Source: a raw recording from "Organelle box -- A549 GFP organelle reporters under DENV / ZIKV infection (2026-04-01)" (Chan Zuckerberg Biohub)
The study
Live human A549 lung adenocarcinoma cells, each well carrying one GFP-tagged organelle marker (SEC61B, TOMM20, EEA1 or CLTA), were imaged in 3D every 6 h on a spinning-disk confocal. Wells were uninfected or infected with dengue or Zika virus, two replicate wells per condition. The collection pairs organelle reporters with label-free images over an infection time course.

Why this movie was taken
It is one of 18 dengue fields with the CLTA marker, from well D4, not chosen for what it shows. Left: GFP-CLTA, marking clathrin-coated vesicles, as a maximum projection that may not span the cells' whole depth (gamma 0.7, reduced in size, brightest parts can saturate). Right: label-free phase of the same field, one plane. Scale 0.352 µm per pixel. Four frames, at 0, 6, 12 and 18 h after the first; filming began a few hours after virus was added, dose not given. No channel reports which cells are infected. Contrast is fixed, with no correction for bleaching, drift or focus. Cells can move, divide or detach unseen between frames. Virtual-stain channels are not shown.

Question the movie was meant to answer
Do the distribution and brightness of the clathrin marker, and the cells' shape and number, change over 18 h in a dengue-exposed well, and would any change differ from uninfected or Zika wells?

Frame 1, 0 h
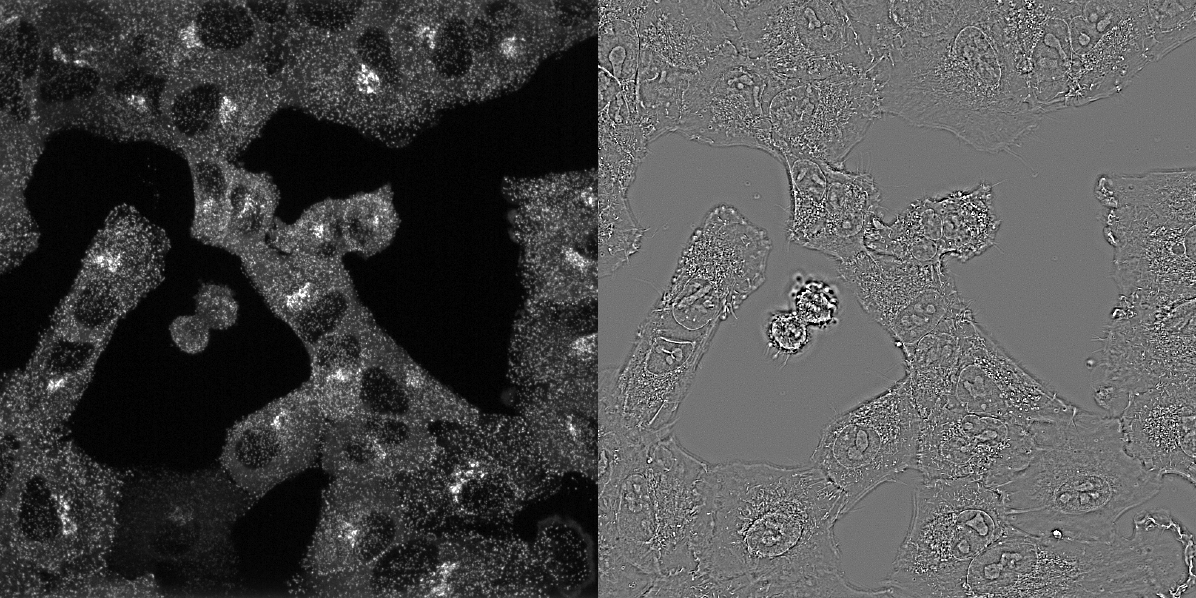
These A549 epithelial cells are running clathrin traffic at both ends of its route. Clathrin triskelia, each carrying light chains such as CLTA, assemble into coats that bud vesicles inward from the plasma membrane and outward from the trans-Golgi network and endosomes, then disassemble back into the cytosol. GFP-CLTA shows all three pools: scattered puncta, probably mostly surface pits and vesicles; a bright cluster beside most nuclei, where the trans-Golgi and recycling endosomes usually lie; and a diffuse haze of probably unassembled clathrin. Puncta over the dark nuclei fit coats above or below them, collapsed by the projection.

In other work dengue often enters through clathrin-coated pits (PMC2592694), but the route depends on serotype and host: in A549 cells DENV-2 was reported to need clathrin, whereas blocking the clathrin route raised DENV-3 yield (PMC4607419). The serotype here is not given. The virus then replicates on ER membranes and leaves through the Golgi. Filming began hours after virus was added, so much of the first entry has probably passed, and the test is whether later infection disturbs this traffic. No marker says which cells are infected.

The cells now look largely healthy: spread, granular in phase, with clear nucleoli, in joined islands with open gaps. One cell is much dimmer, probably from low reporter expression. Two touching round cells lack a compact cluster; they may be new daughters whose Golgi has not reassembled, or detaching, dying cells.

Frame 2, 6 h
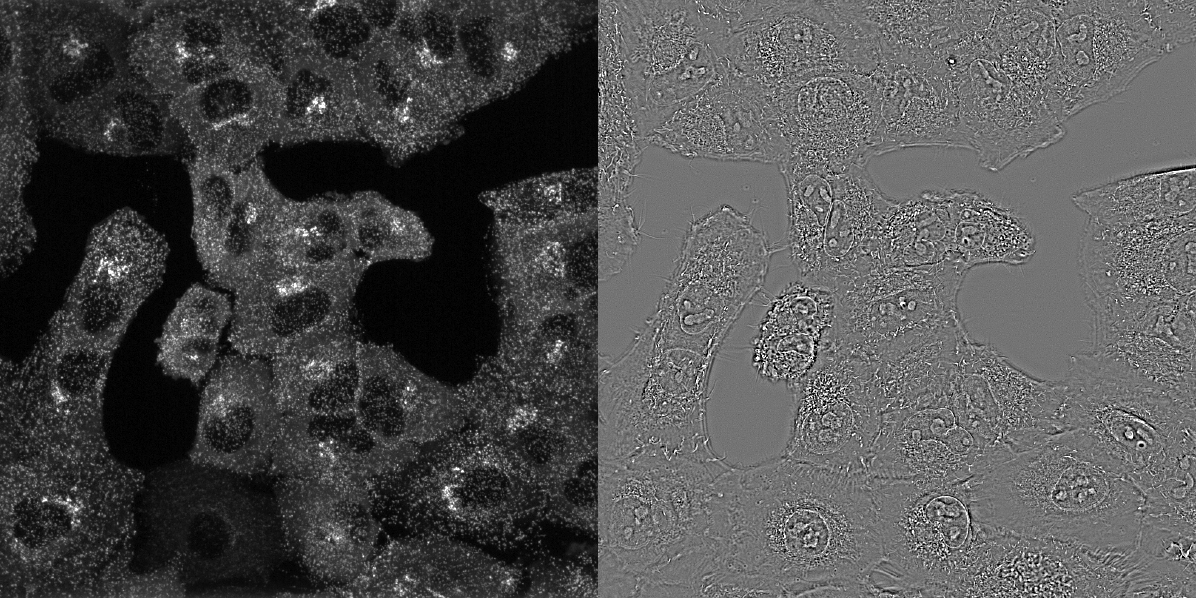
The cells spent these 6 h spreading and closing gaps, behaviour that needs working adhesion, actin and membrane traffic, so nothing here yet looks like viral damage. The islands have pushed into bare ground, which fell from about a quarter of the field to about 15%: the small gap beside the dim cell is filled, and most cells at the centre have flattened and merged more broadly with their neighbours. The cell at the group's free tip spread too, but stays coarsely granular.

The two round cells now form a flatter, joined pair with visible nuclei and small bright CLTA clusters. That favours daughters rebuilding their Golgi and re-adhering after division over dying cells, although no division was seen.

Clathrin keeps its three pools, with a cluster still beside most nuclei, so coat assembly at the trans-Golgi and endosomes probably continues. Surface puncta are about a tenth fainter while the haze is unchanged. Uninfected wells show a similar early fall, so thinner spread cells or bleaching could explain it without any virus-driven loss of coats. The dim cell stays dim, as expected of stably low reporter expression. An early, silent infection remains possible.

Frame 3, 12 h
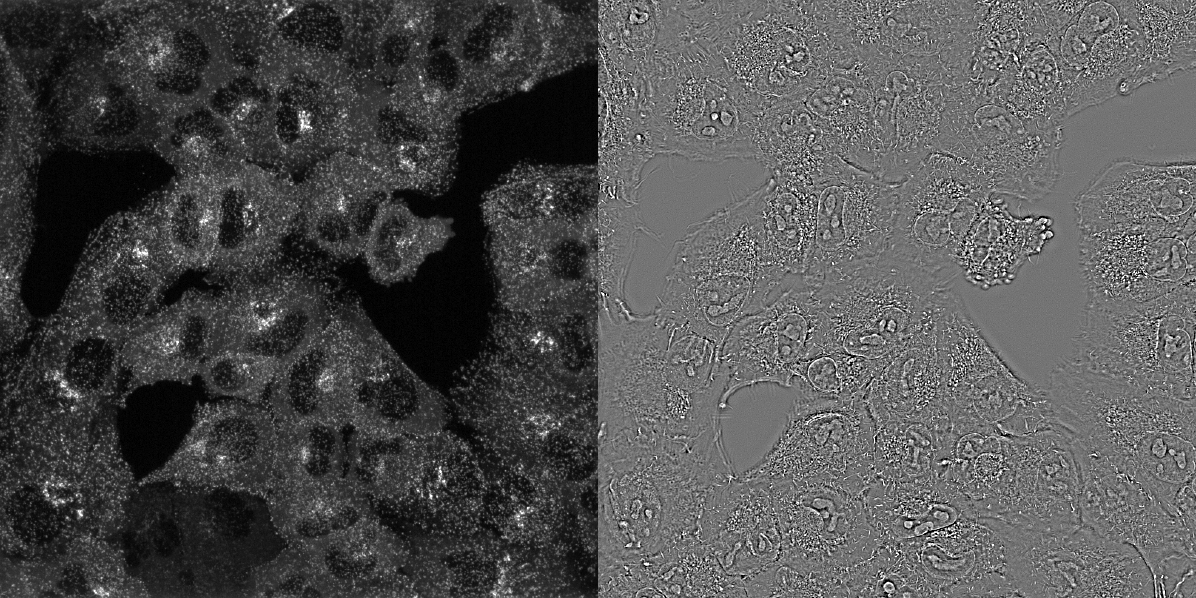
The cells have turned separate islands into a more continuous sheet, with bare ground down to about a tenth of the field, so migration and adhesion still outweigh any viral damage. The central group, which was already bridged to the upper island by a narrow neck, now meets it along a broad front and has also joined the elongated cells beside it, closing most of the channel that held the young pair. Two cells near that spot, each spread with its own CLTA cluster, are probably that pair, further supporting recent division over death. The dim cell's area now holds two nuclei, each with a faint cluster and with a fine seam between them. They are perhaps dim daughters inheriting low expression, though a second dim cell could have moved in.

At some new borders, thin lamellae carry distinct puncta with little haze. Such places hold little cytosol, which supports reading these puncta as coats at the surface membrane.

The coarsely granular cell at the open edge has grown a knobbly, bleb-like margin and a short protrusion, yet covers about the same area as 6 h earlier (roughly 600 µm²). It keeps a nucleus and a CLTA cluster, so active edge remodelling fits better than collapse, though early injury is possible. Elsewhere, clathrin clusters and puncta persist, with no field-wide change attributable to dengue.

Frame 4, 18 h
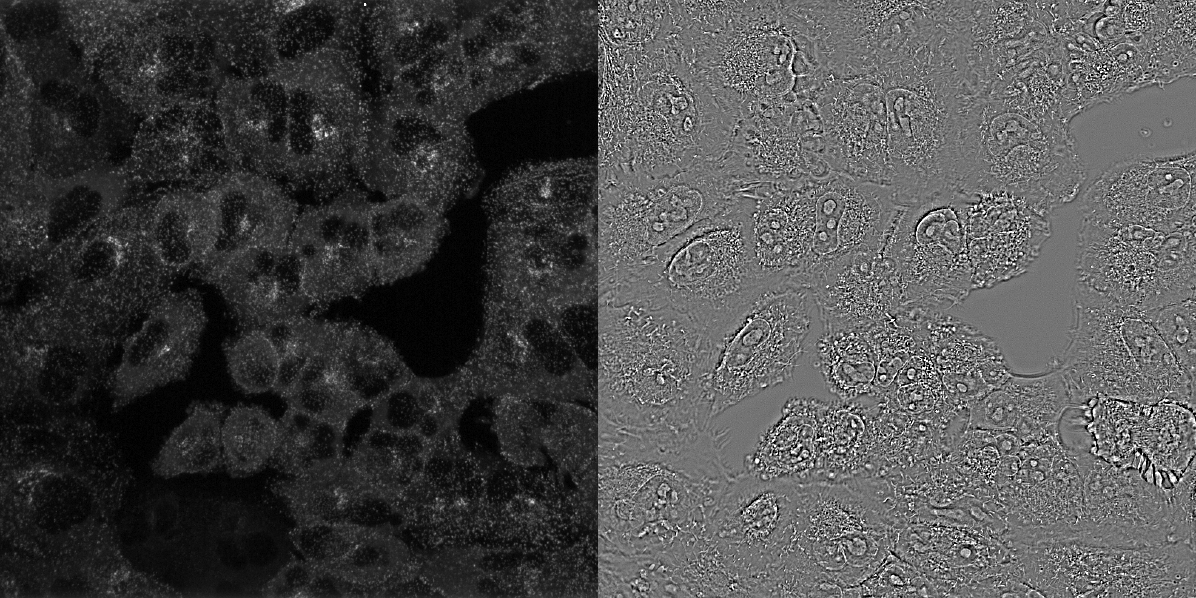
The sheet is now both closing and breaking apart. Cells have filled the bare area at the upper left, and cells cover about 95% of the field in phase. Around the small central gap, though, contacts have loosened: one elongated cell stands partly free, and two compact cells touch where a single spread cell lay. They are probably its daughters, though retracted neighbours could look the same. The cells bordering the gap are crowded, several with nuclei only about 10 µm across, which fits compaction, division or lobed nuclei.

The knobbly edge cell is now smoother and rounder on a similar footprint, so its blebbing margin was probably temporary. On the right, a thick two-lobed body with a cleft, edge fibres and bare space beside it sits where the cells were flat; it could be retracting, dying or a pair of new daughters.

CLTA puncta, clusters and haze have all lost roughly 35–45% of their signal. Disassembling coats should strengthen the haze, so this is not selective coat loss. Simple bleaching fits poorly, because uninfected, Zika and another dengue well keep nearly all their signal over the same interval. The loss is uneven, and thin cell sheets still visible in phase beside the gap give almost no GFP, so a projection missing the lowest layer is likely; lower reporter levels remain possible. Many clusters remain beside nuclei, so trans-Golgi and endosomal organisation probably persists. Dengue could contribute, but with no infection marker this field cannot show it.

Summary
Clathrin coats assemble at the plasma membrane, trans-Golgi and endosomes, bud vesicles, then return their subunits to the cytosol. GFP-CLTA showed all of this as puncta, clusters beside nuclei and a diffuse haze.

At 0 h the A549 cells formed islands with open gaps and one isolated round pair. By 6 h the cells had spread into bare ground, and the pair had flattened and gained small CLTA clusters, as expected of daughters rebuilding their Golgi. By 12 h the islands had merged into a more continuous sheet, while one granular edge cell grew a knobbly margin without shrinking; it had smoothed by 18 h.

At 18 h cells had closed the upper-left gap but loosened around the central one, and a thick two-lobed body with edge fibres stood on the right. From 0 to 12 h puncta faded by about a sixth, as in uninfected wells, while the haze held. Between 12 and 18 h puncta, clusters and haze all fell by roughly 35–45%, yet many clusters stayed beside nuclei. Spreading and adhesion therefore continued alongside local retraction, without evident widespread cell loss.

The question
Partly. Between 0 and 12 h the clathrin layout held while cells spread (0, 6 and 12 h frames). Cell cover rose from about 75% to 95% over 18 h; two uninfected fields rose from about 70% to 93–97%. Probable divisions and cells crossing the field's edge prevent a reliable count of population change.

The 18 h dimming is the one clear difference. It did not appear in two uninfected, two Zika or one other-well dengue field, which kept nearly all their haze and puncta from 12 to 18 h, so bleaching shared by all wells is a poor explanation. Because all three pools faded together and unevenly, and thin sheets still seen in phase almost vanished from GFP, a projection missing the cells' lowest layer is likely. Another field of this same well has later frames recorded as out of focus. Lower reporter level is not excluded.

The movie cannot say whether dengue caused anything: infected cells are unmarked, the other dengue well does not share the dimming, and a few fields cannot settle whether wells differ.

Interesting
1. One elongated cell held its CLTA cluster between its nucleus and its free tip at 0 and 6 h, although the tip did not advance in that time; a cell there had joined the upper island by 12 h. The trans-Golgi may orient toward a free edge, before or without migration. Confidence is low, from one cell; test with a Golgi marker, faster imaging and cluster angles across many edge cells.

2. The dim cell's area held one nucleus at 6 h and two at 12 h, each with a faint CLTA cluster and with a seam between them, all in dim cytoplasm. Low reporter expression may pass through division; the seam argues against failed cytokinesis, but a second dim cell could have moved in. Dim cells also occur in uninfected wells, so dengue need not be involved. Confidence is moderate for persistent dimness, low for the cause; test with nuclear and membrane labels and lineage tracking.

3. Compact cells (the 0 h pair, the 18 h touching pair) showed more haze relative to distinct puncta than many spread cells. Rounding or recent mitosis may limit surface coats, but greater thickness alone could raise haze. Confidence is low; test with TIRF, transferrin uptake and a mitotic marker.

